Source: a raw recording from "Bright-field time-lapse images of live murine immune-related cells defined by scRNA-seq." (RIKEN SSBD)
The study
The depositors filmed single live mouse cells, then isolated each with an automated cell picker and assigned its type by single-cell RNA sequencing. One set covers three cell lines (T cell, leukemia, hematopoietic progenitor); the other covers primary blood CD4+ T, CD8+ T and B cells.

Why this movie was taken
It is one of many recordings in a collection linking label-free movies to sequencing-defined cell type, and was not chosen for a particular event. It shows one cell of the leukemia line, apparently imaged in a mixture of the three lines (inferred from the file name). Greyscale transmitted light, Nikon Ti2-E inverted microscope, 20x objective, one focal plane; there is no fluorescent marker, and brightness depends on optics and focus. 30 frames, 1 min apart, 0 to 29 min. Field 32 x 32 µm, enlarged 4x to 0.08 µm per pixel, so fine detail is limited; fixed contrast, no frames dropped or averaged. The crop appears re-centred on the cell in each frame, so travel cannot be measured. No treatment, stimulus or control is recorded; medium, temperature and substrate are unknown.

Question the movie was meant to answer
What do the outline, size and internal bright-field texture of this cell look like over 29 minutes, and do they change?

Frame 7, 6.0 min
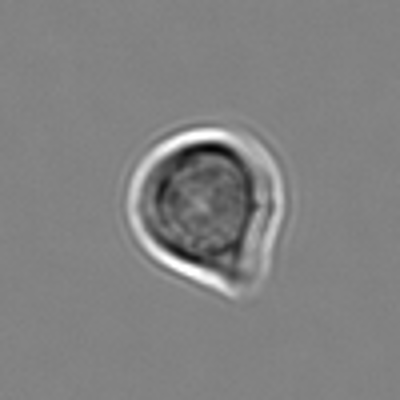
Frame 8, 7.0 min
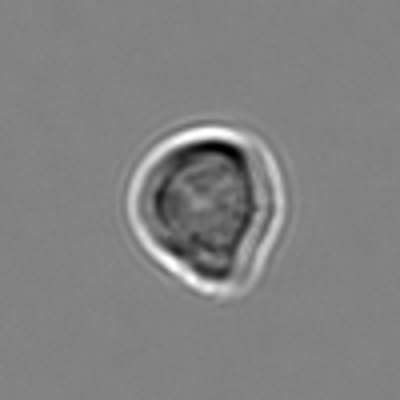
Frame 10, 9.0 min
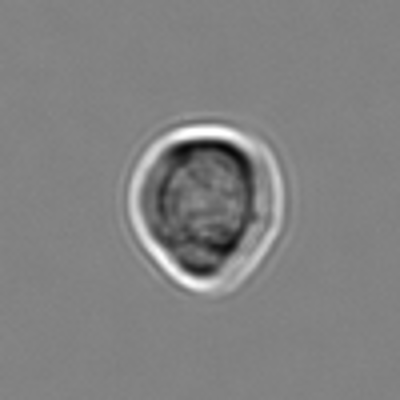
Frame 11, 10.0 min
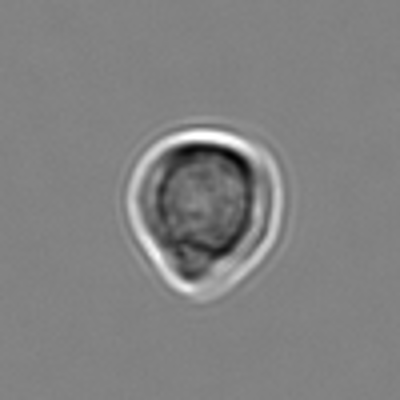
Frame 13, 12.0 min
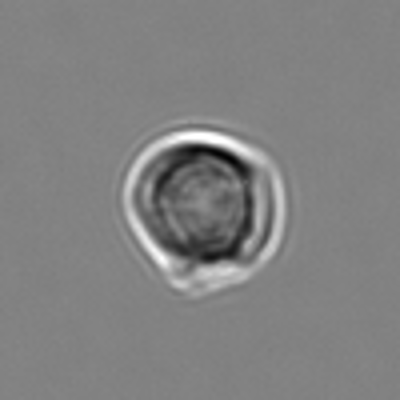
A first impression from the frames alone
The two tapers may be one structure travelling around the margin, with the crescent's end following it. Seen: the point or blunt end present at 5-6 min moves in one direction along the margin, away from the crescent's mid-flank, through the blunt stage (7-9 min), the second taper (10 min) and the emptied corner (11-12 min). A pale organelle-poor zone lies between the crescent and the tip at 10-11 min, and by 12 min it forms a continuous fringe out to the tip's corner. This revises my summary, which treated the second taper as a separate event farther from the crescent. Inference: a laterally moving zone of weak or contractile cortex, with thin cytoplasm filling in behind it, could explain the lobe, tapers and fringe as one process. A small in-plane turn accounts for part of the shift, and rolling is the main rival. Established: travelling cortical contraction and actin waves occur in other cells.

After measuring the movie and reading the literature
Cell's lobe shifts as the cell turns
In one of six filmed cells, a single lobe shifted by under a tenth of the way round the edge in about five minutes, and since the cell turned the same way by about half as much or more, a wave travelling along its surface is not shown.

In one of six cells examined, a leukemia cell about 6.3 um in mean radius with a pale crescent on its right, a lobe at the lower edge is pointed at 5-6 min, blunt at 7-9, pointed again at 10 and emptied by 12-13. Are the two points one structure travelling along the edge?

The deciding test, motion relative to fixed surface marks, could be run only in part and did not support travel. A dark kink on the crescent flank is the sole surface landmark. While it is clear (frames 6-10) the tip stays about 72-81 deg from it by one measure, and 66-81 deg, with no forward trend, by another. If the kink's weak later readings are trusted, there is no net travel at all. Tests needing 3D imaging, faster sampling or actin, myosin and membrane labels cannot be run here, so every cause is untested.

That it is one lobe is better supported. Its height above a fitted circle dips to about 1.0 um between the points without vanishing. A bulge already stood there at 2-4 min. Brief collapse and regrowth between one-minute frames remains possible.

The lobe centroid moves from 69-76 to 102 deg, but not steadily: peak curvature steps back in frames 6-9 and again in frame 13. The cell turned the same way: interior texture about 17 deg and the ring outside the lobe 11 deg by frame 12. Single steps jitter by up to 9 deg, although their sum was near zero over later quiet frames. The left flank turned slightly the other way, so this was not rigid rotation. About 9-25 deg remains after subtraction, close to the error.

The far side of the lobe advanced first (frames 7-10); the crescent side withdrew later (frames 9-13). The crescent's outer end followed, 65 to 96 deg, while its upper end moved only about 10 deg. At 12 min the pale area is two pieces, not one fringe: the crescent, and a patch where the lobe had been.

My reading is one lobe on a turning cell, emptying from one side, at about even odds. A travelling cortical zone is less likely than simple turning or rolling.

There is no projection or averaging. Re-centring shifts the crop but does not rotate it; 4x enlargement limits detail; a single plane hides rolling, which could produce part of the shift.

None of five other movies repeated the drift, but four change too fast per minute to test it. The nearest opened paper, PMC3305346, reports curvature waves in non-adherent Dictyostelium at about 35 um/min. What is left as new is, at most, one slow and unproven case. The record does not mention it.

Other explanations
1. In-plane turn or partial rolling explains the whole shift, about 22%. For: kink and tip move together, even in frames 11-13 if the weak kink is real; the kink fades after frame 10. Against: texture turned about 17 deg against a tip shift of 26-34 deg; the left flank did not turn; interior correlation stayed 0.62-0.80 in frames 6-12, like most later steps, though it fell to 0.54 at frames 13-14. One focal plane cannot exclude rolling.
2. Laterally travelling zone of weak or contractile cortex with thin cytoplasm filling in behind (the first reader's idea), about 18%. For: net shift of about 9-25 deg after subtracting texture or ring rotation; widening ahead, then withdrawal behind. Against: no forward motion relative to the kink; small backward steps in frames 6-9 and 12-13; a single pass of under a tenth of the perimeter; no label. The kink may itself belong to the moving zone.
3. Two separate protrusions, about 7%. For: the lobe is blunt in between and sampling is once a minute. Against: height stays at or above about 1.0 um between the points.
4. Focus, centring or segmentation artefact, about 3%. Against: area 124-130 um2 in frames 6-13, no repeated frames, shift seen in dark cone and outline alike.

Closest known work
Nearest: PMC3305346 (opened, passages read). Regions of high curvature travel along the sides of non-adherent Dictyostelium at about 35 um/min and are absent in myosin II null cells. Same: a high-curvature feature shifting along a cell edge. Differs: far faster, repeated, front to back in polarised cells; here about 0.9 um/min gross, once, half or more possibly turning. Left as new: at most one slow example in a leukemia cell.
PMC8982894 (opened, passages read): periodic contraction waves travel round mouse blastomeres, period 80-150 s; here no periodicity.
PMC12148041 (opened, passages read): labelled actomyosin waves deform swimming Drosophila fat body cells; here no label.
PMC3914813 (opened, passages read): cites protrusions and lateral waves travelling round spreading cells; adherent lamellipodia, not a lobe on a round cell.
PMC9337749 (opened, word search): bleb review; no passage on travelling or rotating blebs was returned.
PMC5762918 (not opened, abstract only): fast cortical waves in immune cells.
Circus movements of blebs round embryonic cells are recalled, not tested; no paper on them was found.

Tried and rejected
Absolute-difference segmentation: diffraction fringes made false corners in the main movie, so a bright-rim contour was used there; the cross-movie survey still uses the coarser method. First contour script crashed. The outer-to-inner gap measure became meaningless at the lobe. Automated kink and inner-band (r 50-60) detection failed in several frames. Outline correlation for rotation hit its 30 deg limit and was discarded. Tests that could not be run: surface markers, 3D stacks, faster sampling, actin or myosin labels.

